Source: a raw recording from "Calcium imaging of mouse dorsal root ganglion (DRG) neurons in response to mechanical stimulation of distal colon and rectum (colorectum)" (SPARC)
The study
The authors record DRG neurons while the attached distal colon and rectum (colorectum) is stimulated mechanically, then chemically, to characterise colorectal afferents and locate them among thoracolumbar and lumbosacral ganglia.

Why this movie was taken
It is one of many recordings, not chosen for its content and possibly uneventful. It shows a live ex vivo L1 ganglion from mouse 20200826 (zymosan group; sex and age not given). VGLUT2 sensory neurons express GCaMP6f (brighter when calcium rises); widefield. The stimulus, read from the file name, is probably graded distension (15 to 60 mmHg); onset times are not recorded. Only a small share of a ganglion's neurons serve the colon. Left: fluorescence as deposited, reduced in size. Right: same field, aligned, showing each spot's rise over its baseline relative to its surroundings (black none, white 7%), lightly smoothed, with one contrast throughout. This panel hides field-wide changes; focus shifts, movement or debris can light it up, and rings or crescents on shifts are probably dust. One frame in 7 of 1225 was kept (175), so brief events can be missed. No time stamps; complete recordings of this series last about 30 to 35 s. Scale unknown.

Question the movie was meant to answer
Do any neurons in this ganglion change calcium during colorectal stimulation, and if so which and when?

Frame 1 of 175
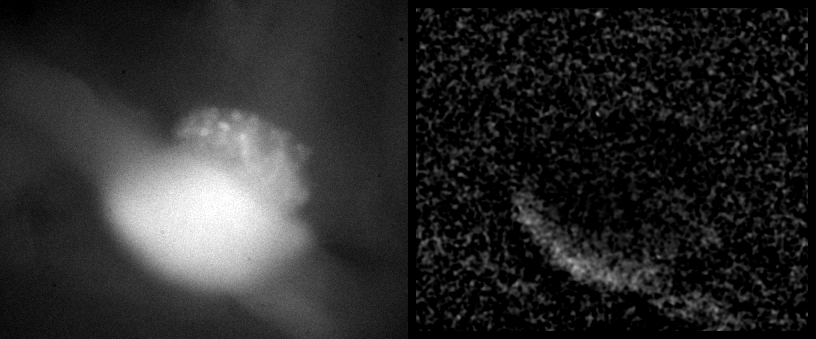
This L1 dorsal root ganglion holds the cell bodies of sensory neurons, each sending one axon branch toward the periphery and another toward the spinal cord. The dim bands leaving the bright oval mass at both ends are probably its nerve and root. The round spots crowded on one flank are individual VGLUT2-lineage somata lying near focus. The larger mass is also packed neurons, but out of focus here, so their GCaMP6f light blurs together and single-cell responses there would be hard to separate; a second recording of this ganglion, focused at another depth, resolves somata in the mass and blurs the flank instead.

When the colorectum is stretched, mechanosensitive endings depolarise and fire. In sensory neurons generally, spikes reaching the soma open voltage-gated calcium channels, and GCaMP6f brightens within a fraction of a second, then fades more slowly as calcium is cleared. Distension should therefore light up only the few neurons that serve the colon, perhaps more of them at higher pressure; zymosan treatment is typically used to sensitise such afferents.

For now the somata show resting fluorescence, whose differences probably reflect reporter level, depth and resting calcium rather than firing. No soma-sized rise stands out. The broad crescent in the change panel follows the ganglion's edge and continues along the nerve, which suits slight tissue displacement or defocus better than neuronal activation.

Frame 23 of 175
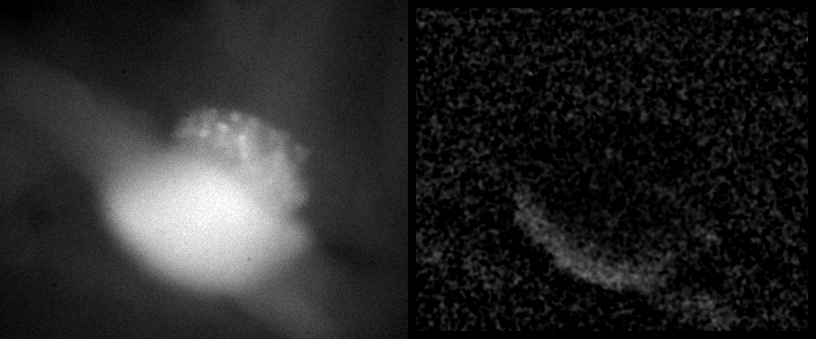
The ganglion is displaced early in this stretch, while its resolvable neurons stay at rest. Between about frames 7 and 10 the flank somata shift together by a small fraction of a soma width, toward the blurred mass, and then hold that position. The mass dims by 2 to 4% in the same step and the crescent along its edge loses strength, so both come from the shift rather than from slow settling alone. A small step that is then held could be the first pressure rise tugging the tissue through its attachments, but with no recorded onset that is a guess.

No soma on the granular flank brightens and then fades as a spiking cell should. If distension has begun, its pressure may still be below threshold for these cells, or none of the neurons in focus may serve the colon. Brief or weak responses, and any in the blurred mass, could escape detection.

After the step, ganglion and background dim slowly together. A change shared with tissue outside the ganglion points to fading light or bleaching rather than calcium clearance in its neurons.

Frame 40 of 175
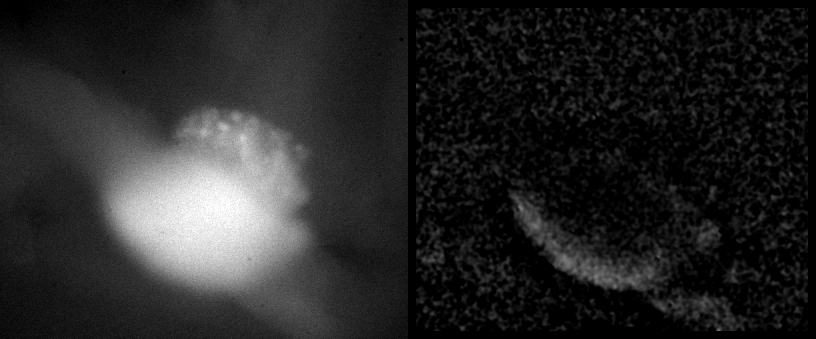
The ganglion swings back toward the position it held at the start, while its resolvable neurons stay quiet. At frame 32 the blurred mass brightens by about 3% in one step of roughly 0.2 s; over frames 32 to 37 the flank somata move back by most of the shift made near frame 9, and the crescent along the edge and adjoining nerve regains its early strength. The displaced state therefore lasted about 23 frames, between four and five seconds. A shift that is made, held and undone looks like an imposed step rather than drift. Colorectal filling and emptying could tug the ganglion this way, but without a recorded onset that is a guess.

A round patch at the opposite margin, below the granular flank, becomes clearer at the same time. It is broader than the resolvable somata and changes with the crescent, so shared movement or focus is likelier than a spiking neuron, though calcium in blurred cells cannot be excluded. No individual soma on the flank shows a convincing rise.

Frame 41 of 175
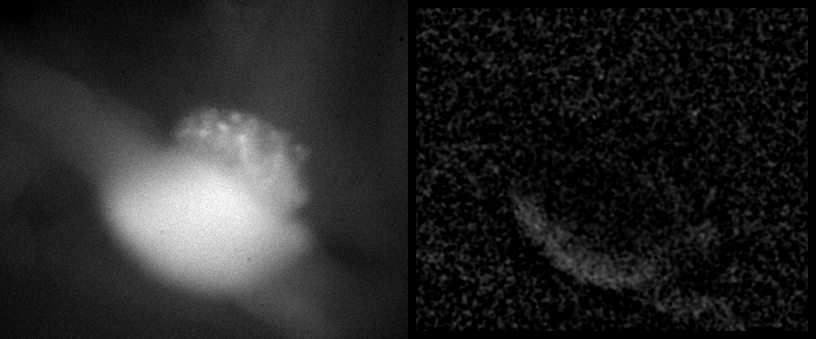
The ganglion is displaced again, with no resolvable neuron visibly firing. In a single step, roughly 0.2 s if this recording has the usual length, the flank somata jump together in the same direction as near frame 9. The blurred mass dims by 3 to 8%, most toward its lower edge, and the crescent, the stretch over the adjoining nerve and the patch at the opposite margin weaken with it. Tissue just outside the mass brightens slightly instead, as expected if the mass goes further out of focus and spreads its light. This is a second departure from the starting position, about nine frames after the return at frame 32.

The joint change strengthens the movement reading for the patch. Calcium in sensory-neuron somata is generally cleared over several hundred milliseconds or longer, at rates that differ between cells, so separate neurons and axons would be unlikely to fade in step this quickly. Calcium change in blurred cells is still not excluded.

The somata on the granular flank keep their resting pattern, so there is still no evidence of a colorectal response.

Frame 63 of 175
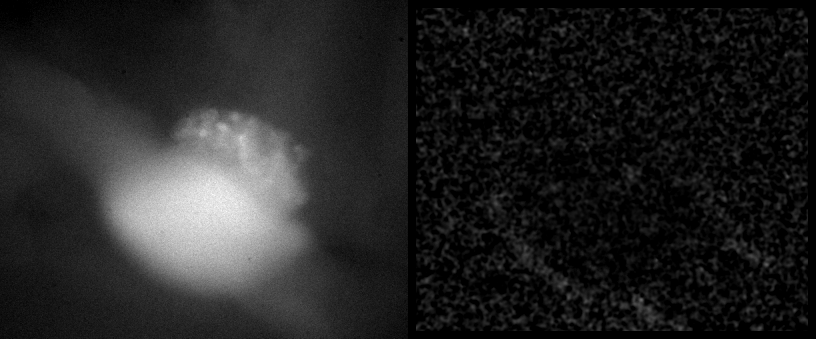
The ganglion stays in its second displaced position throughout this stretch, already more than four seconds, while its resolvable neurons stay at rest. The flank somata barely move after frame 45, yet the blurred mass dims by a further 4 to 8% and its margin becomes slightly more diffuse, so the remaining creep is mainly in focus or tilt. The old crescent fades and is nearly gone by frame 55, while a thinner band builds just outside its former place, with a faint streak beyond the ganglion's opposite side. Neurons do not relocate their calcium signal outward past the mass, so defocus fits best; the surroundings also darken slowly, so bleaching or fading light contributes.

One faint spot, broader than the sharp somata, deserves watching just inside the blurred mass where it meets the granular flank. It rises over frames 54 to 58 and is still present at 63, at most about 1% above its surroundings. An out-of-focus neuron slowly accumulating calcium could do this, but the rise begins nearly three seconds after the shift at frame 41, is barely above noise and sits near a brightness border. I would call it a candidate, not a response.

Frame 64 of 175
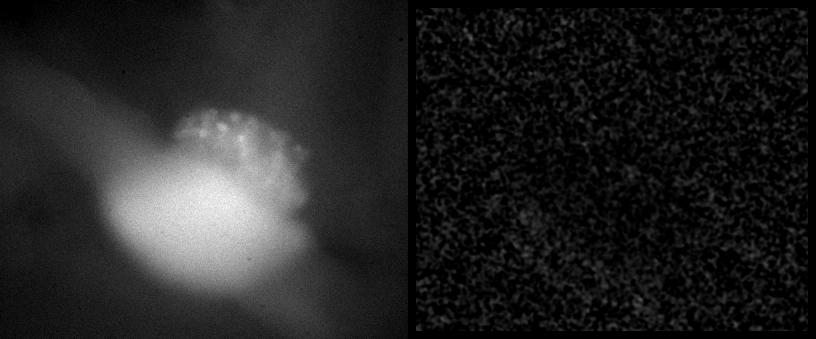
The ganglion has not visibly moved since the last view, and no resolvable neuron clearly fires. The flank somata hold the same position and the blurred mass is within about 1% of its previous brightness. The thinning of the outer band and the opposite streak in the change panel therefore cannot be read as tissue slipping back at this moment, or as calcium being cleared; that panel blends neighbouring frames in time, so it can run slightly ahead of the tissue.

The candidate spot just inside the mass stays in place at about the same strength. With the ganglion still, its persistence allows a slow calcium rise in one blurred neuron, but it remains barely above the flicker and is not evidence of a colorectal response.

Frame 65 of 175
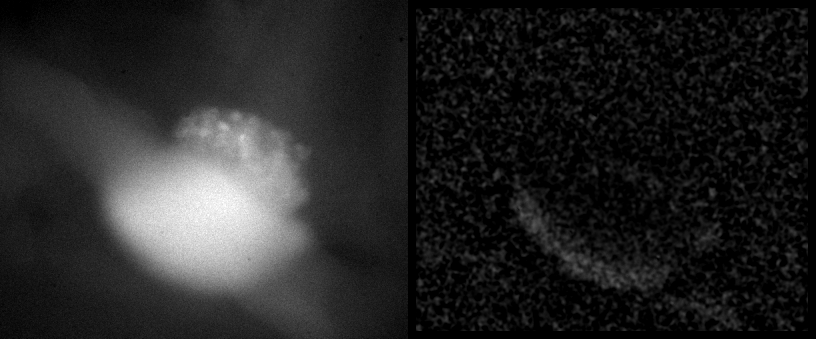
The ganglion swings back toward its starting position, and no resolvable neuron clearly fires. Within one step, about 0.2 s, the flank somata jump by a small fraction of a soma width, the blurred mass brightens by 4 to 8%, and the crescent returns inside the edge together with the patch at the margin below the granular flank. The somata look slightly softer as the mass sharpens, which points to a change of focus or tilt as well as position.

The timing is now informative. The ganglion was displaced near frames 9 and 41 and returned at 32 and 65, so each displaced period lasts about 23 to 24 frames, close to five seconds. In a related published preparation, colorectal distension was given as four 5 s pressure steps (PMC6513768). Distension pulling on the tissue is therefore a reasonable guess, though no pressure record confirms it.

The candidate spot stays visible, slightly weaker, as the ganglion moves. A pure edge artefact should have changed abruptly here, so slow calcium in one blurred neuron remains possible, but the signal is still under 1%.

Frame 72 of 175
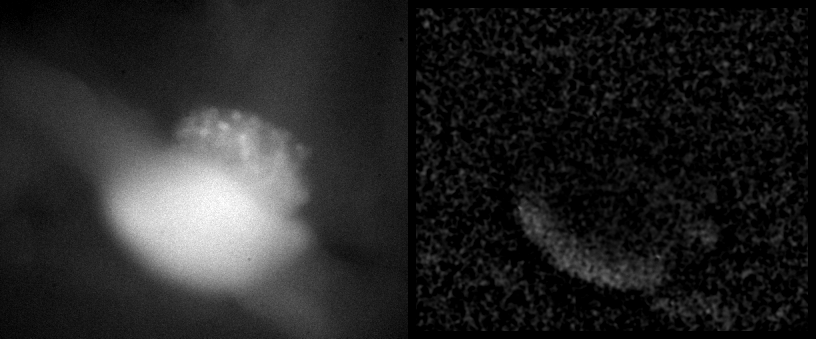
The ganglion rests near its starting position for these eight frames, about a second and a half, while the resolvable neurons stay quiet. The flank somata hold still from frame 66 to 72 and the blurred mass keeps nearly constant brightness after the jump at 65. The crescent inside the edge and the stretch over the adjoining nerve or root strengthen modestly to about frame 71. Their easing at 72 is not matched by any change in the ganglion itself, so it should not be read as movement or calcium clearance.

The crescent's third appearance, again after a displaced period of about five seconds, fits repeated imposed steps with pauses better than irregular drift. A smooth band along the border, shared with the nerve, still suits displacement and focus better than the scattered few neurons expected to serve the colon.

The candidate spot fades slowly through this pause without jumping, while a faint haze appears beside it along the flank-mass border. Slow clearance in one blurred neuron would allow that, but movement at this border also produces change. No flank soma shows a distinct rise.

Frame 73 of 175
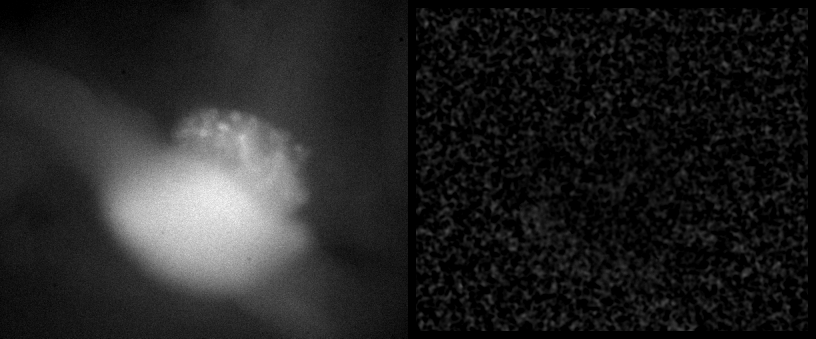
The ganglion begins a third displacement, and no resolvable neuron fires as it does so. In one step, about 0.2 s, the flank somata jump in the same direction as near frames 9 and 41, and the blurred mass dims by 6 to 12%, about twice as much as at 41. The crescent inside its edge falls almost to flicker, and the stretch over the nerve or root and the patch below the granular flank go with it. The somata on the flank look crisper again as the mass blurs, which points to a change of focus or tilt.

The pause since frame 65 lasted eight frames, like the nine-frame pause before frame 41, so the motion keeps a regular rhythm. That regularity makes a programmed stimulus such as stepped distension a likelier driver than random drift, though this remains a guess.

With the somata sharper, none stands out above flicker. The earlier candidate spot is weaker, continuing its slow fade with no new rise at this onset, so there is still no evidence of a colorectal response.

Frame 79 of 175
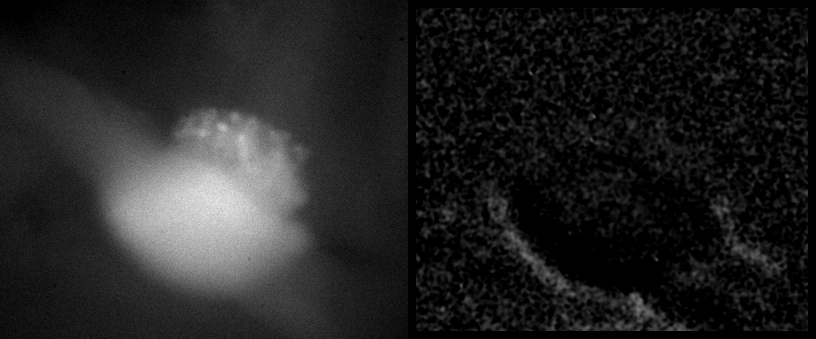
The ganglion moves further into its third displacement, while its resolvable neurons stay at rest. The shift of the flank somata is completed at frame 74, and the blurred mass then dims by another 3 to 6% through frame 79. The thin band just outside the margin reappears at 73 to 74, with a streak beyond the opposite side, and both strengthen over about the next second.

Light gained outside both margins, with a growing deficit just inside, is what a mass gives when it goes further out of focus and spreads its light. Firing neurons would brighten within their own somata, so calcium explains this poorly.

The movement is already larger than in the two earlier displaced periods, and the mass is dimmer than in either. Growth from step to step is what rising distension pressure could produce by pulling harder on the tissue, but bath or bleaching effects add to the dimming and no pressure is recorded. The flank somata are crisper than before, yet none brightens distinctly, and the earlier candidate sinks back to flicker.

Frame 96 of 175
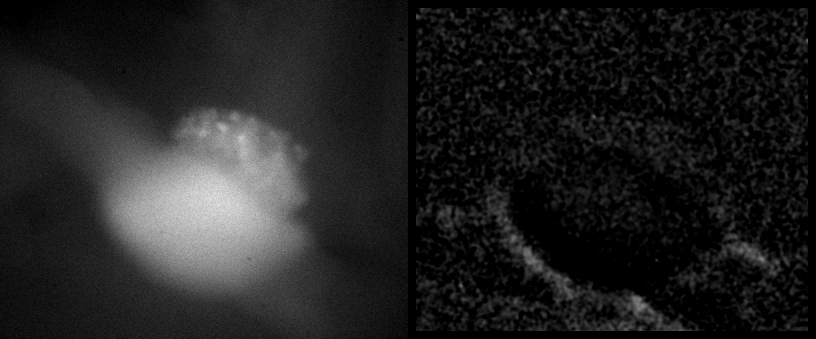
The ganglion holds its third displaced position, and its resolvable neurons stay at rest. The flank somata keep the same place to within a tiny fraction of a soma width, and the band outside the margin and the streak beyond the opposite side strengthen to about frame 85 and then persist. The blurred mass dims by another 3 to 6%, with the surroundings also slowly darkening, so fading light or bleaching adds to the defocus. Counting from frame 73, the hold has lasted 24 frames, close to five seconds and the same as the two earlier ones. That equal length supports an imposed step, such as a held colorectal pressure, over irregular drift, though no pressure record confirms it.

A faint, broad haze lies over the granular flank and its border with the mass. It has no soma-sized peak, and the adjacent mass is dimmer while the flank is in better focus, so relative contrast explains it better than firing. With the somata this crisp, a strong response in them should have shown; weak or brief ones could still be missed.

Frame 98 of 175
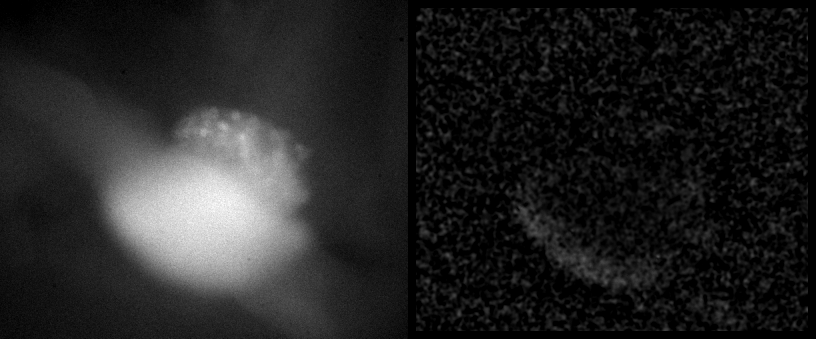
The ganglion swings back from its third displacement, and no resolvable neuron fires distinctly. Over about 0.4 s the blurred mass brightens by 13% at its centre and by nearly a quarter near its lower edge, the nerve or root beyond it strengthens, and at frame 98 the flank somata jump back by a small fraction of a soma width. The outer band mostly fades at frame 97, and the crescent inside the margin replaces it at 98.

The tissue just outside the margin darkens slightly while the mass brightens. Stronger excitation would have raised both, and calcium entry would not darken the surroundings, so light gathering back into a better-focused mass fits best. The flank somata gain only about 3% and soften a little, as if the ganglion tilts or changes depth.

This third return comes 33 frames after the second, which itself came 33 frames after the first. Synchronous calcium entry into the blurred neurons is not excluded as a small part of the brightening, but the flank somata show no distinct rise of their own.

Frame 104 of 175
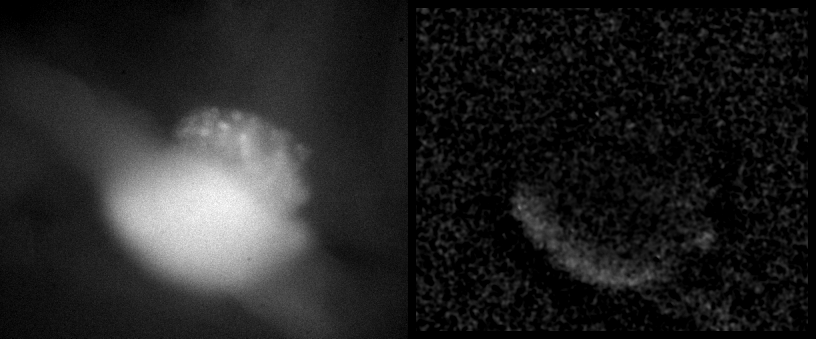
The ganglion settles into its starting-side position during this pause, while its resolvable neurons stay at rest. The flank somata creep a little further in the direction of the return at frame 98, and the blurred mass dips slightly to frame 100 and regains its brightness by 104. The crescent inside its margin thins and then strengthens in the same way, with a faint trace over the nerve or root beyond. The same slow approach followed the return at frame 32, as expected of soft tissue relaxing after a pull.

A compact round patch at the margin below the granular flank emerges alongside the crescent. One or a few blurred neurons could lie there, but the patch has risen at each return and vanished at each later displacement, together with the crescent and the mass. Shared movement or focus therefore remains likelier than firing. No flank soma rises distinctly, so there is still no convincing colorectal response.

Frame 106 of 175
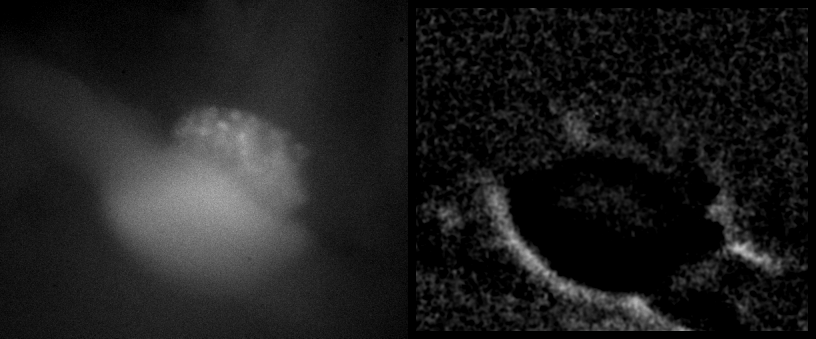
The ganglion is displaced a fourth time, abruptly and far more strongly than before, and no neuron visibly fires. Nothing moves at frame 105; then, within one step of about 0.2 s, the blurred mass loses about a third of its brightness at its centre and half toward its lower edge, and the nerve or root beyond it fades. The flank somata dim by 11 to 20% and shift by a small fraction of a soma width, yet stay crisp. Dense neurons and axons would not clear calcium together this fast from rest, and bleaching is slower.

Tissue just outside the margin brightens by about 15% as the mass dims, and the margin becomes more diffuse. Loss of excitation light alone could not brighten the surroundings, so the mass has probably tipped or sunk out of focus while the flank stays near it; some light is also lost from the field as a whole.

The onset comes 33 frames after the third, continuing the rhythm. A stronger pull fits the highest of four distension steps, but that is a guess. The patches on the flank near the nerve and inside the mass are probably tissue that dimmed less than its surroundings. A small calcium rise would be masked here.

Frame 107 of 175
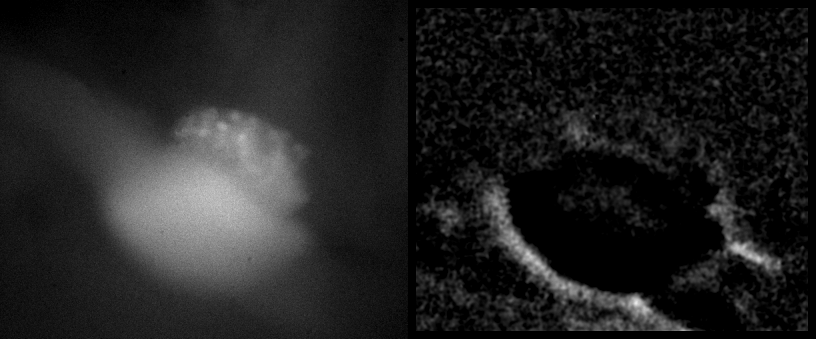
The ganglion partly recoils from its fourth displacement, and no neuron visibly fires. Within one step, about 0.2 s, the blurred mass regains roughly a third of the brightness just lost, and the flank somata and the nerve or root brighten with it. The somata keep moving sideways in the direction of the displacement while this happens, so the recoil is in depth or tilt rather than a return to the starting position. An overshoot that settles is what an abrupt pull on soft tissue could give. Spiking can brighten GCaMP6f this fast, but it would have to engage most neurons and axons together just after an equally sudden collapse.

The outer band and the streak beyond the opposite margin do not weaken yet, although the mass is already brighter; that panel blends neighbouring frames, so it lags a change this fast.

The faint patches on the flank near the nerve and inside the mass persist without a soma-sized peak, so there is still no convincing colorectal response.

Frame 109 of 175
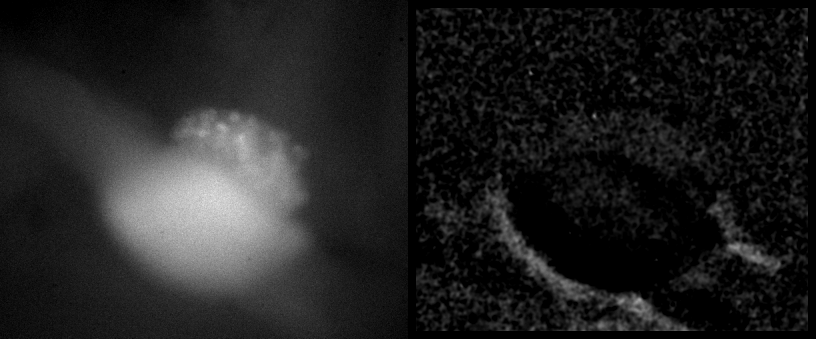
The ganglion settles into its fourth displaced position, and no neuron visibly fires on its own. Over about 0.4 s the blurred mass brightens slightly at frame 108 and more clearly at 109, and the flank somata and adjoining nerve or root brighten with it. The recovery is incomplete: the centre of the mass remains about 12% dimmer than before the displacement, and its lower edge about a fifth dimmer. The flank somata have now moved by roughly a quarter of a soma width from their place at frame 105, further than in any earlier displacement. A rise shared by cell bodies and axons fits tissue recoiling toward focus better than firing in the few colonic afferents, although synchronous calcium entry in blurred neurons is not excluded.

The outer band and the opposite streak weaken as the mass recovers, as they should if they are light spread from it.

The patch on the flank near the nerve spreads into faint haze. This supports tissue that had dimmed less than its surroundings, rather than a responding neuron; no colorectal response is evident.

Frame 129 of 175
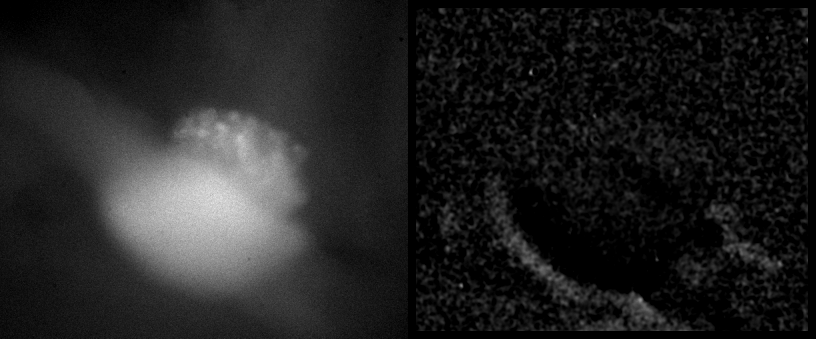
The resolvable neurons stay at rest for roughly another four seconds, while the ganglion holds its fourth displaced position and only wavers. The flank somata remain near their new place, creeping slightly further along. The band outside the margin and the streak beyond the opposite side weaken a little by about frames 116 to 119, strengthen through 126 and ease again by 129. The blurred mass dims by 7% and recovers over the same frames, while the surroundings do not dim with it. That opposition favours small changes in focus or tilt over lamp changes, and separate neurons would be unlikely to keep such step across both margins.

A diffuse patch remains just inside the opposite streak, near the tissue edge. It is broader than a soma and was already faintly present at frame 109, so I would not call it a response.

By frame 129 the hold has lasted 24 frames since frame 106, close to five seconds and equal to the earlier ones. The flank somata stay crisp, so strong sustained firing in them should have been visible. Rapidly adapting or weakly driven colonic neurons, and cells in the blurred mass, could still be missed.

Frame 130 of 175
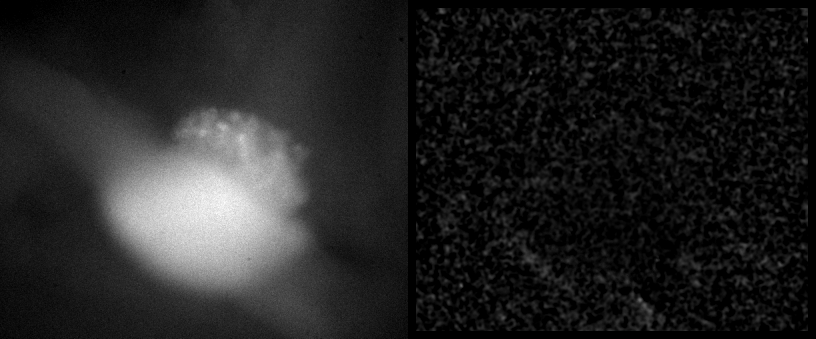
The ganglion swings back from its fourth displacement, and no resolvable neuron fires distinctly. Within one step, about 0.2 s, the flank somata jump by more than in any earlier single step, still a small fraction of a soma width, toward their starting position. The blurred mass brightens by 13% at its centre and by about a quarter near its lower edge, while the somata gain only a few per cent. The band outside the margin fades to a trace, and the streak beyond the opposite side, the diffuse patch beside it and the deficit inside the mass largely vanish together.

The bath near the mass darkens as the mass brightens, so light is gathering back into a better-focused mass rather than rising overall. Dense blurred neurons taking up calcium together could also brighten the mass, and the change panel would hide such a broad rise, but the simultaneous movement points to a mechanical cause.

This fourth return comes about 33 frames after the third, after a hold as long as the others. Four equal holds of about five seconds match a programme of four distension steps, though that link is inferred. Nothing here identifies a responding neuron.

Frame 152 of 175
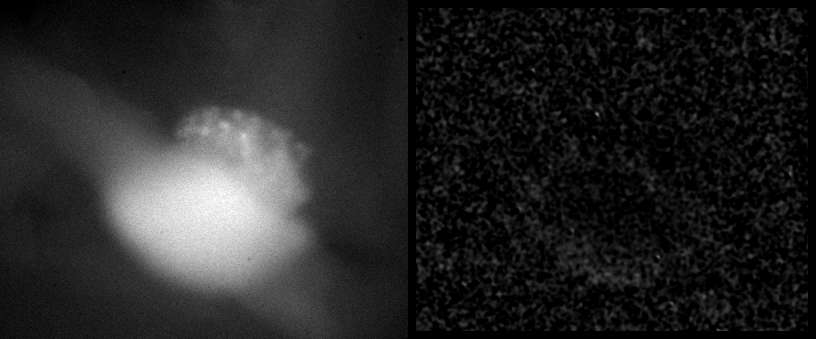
The ganglion finishes its return and then brightens together with everything around it, while no resolvable neuron fires distinctly over roughly four seconds. The flank somata keep moving back through about frame 134 and end slightly beyond their starting position. The band outside the margin and the opposite streak are faintly present around frames 132 to 137 and give way by 141 to a broad, faint haze inside the margin.

At frames 143 to 145 a different change follows: the somata creep a little further and soften, and the mass, the nerve and the bath outside the ganglion all brighten within about 0.4 s. The bath gains proportionally more than the flank somata. Neuronal calcium could not brighten bath that holds no ganglion neurons, so a change in illumination, stray light or fluid is likelier. Emptying the colorectum at the end of a stimulus could do this, but that is a guess.

Sustained calcium entry into blurred neurons could add to the lasting haze, but it is far broader than a soma and follows the margin. The flank somata keep their resting pattern, so no colorectal response is evident.

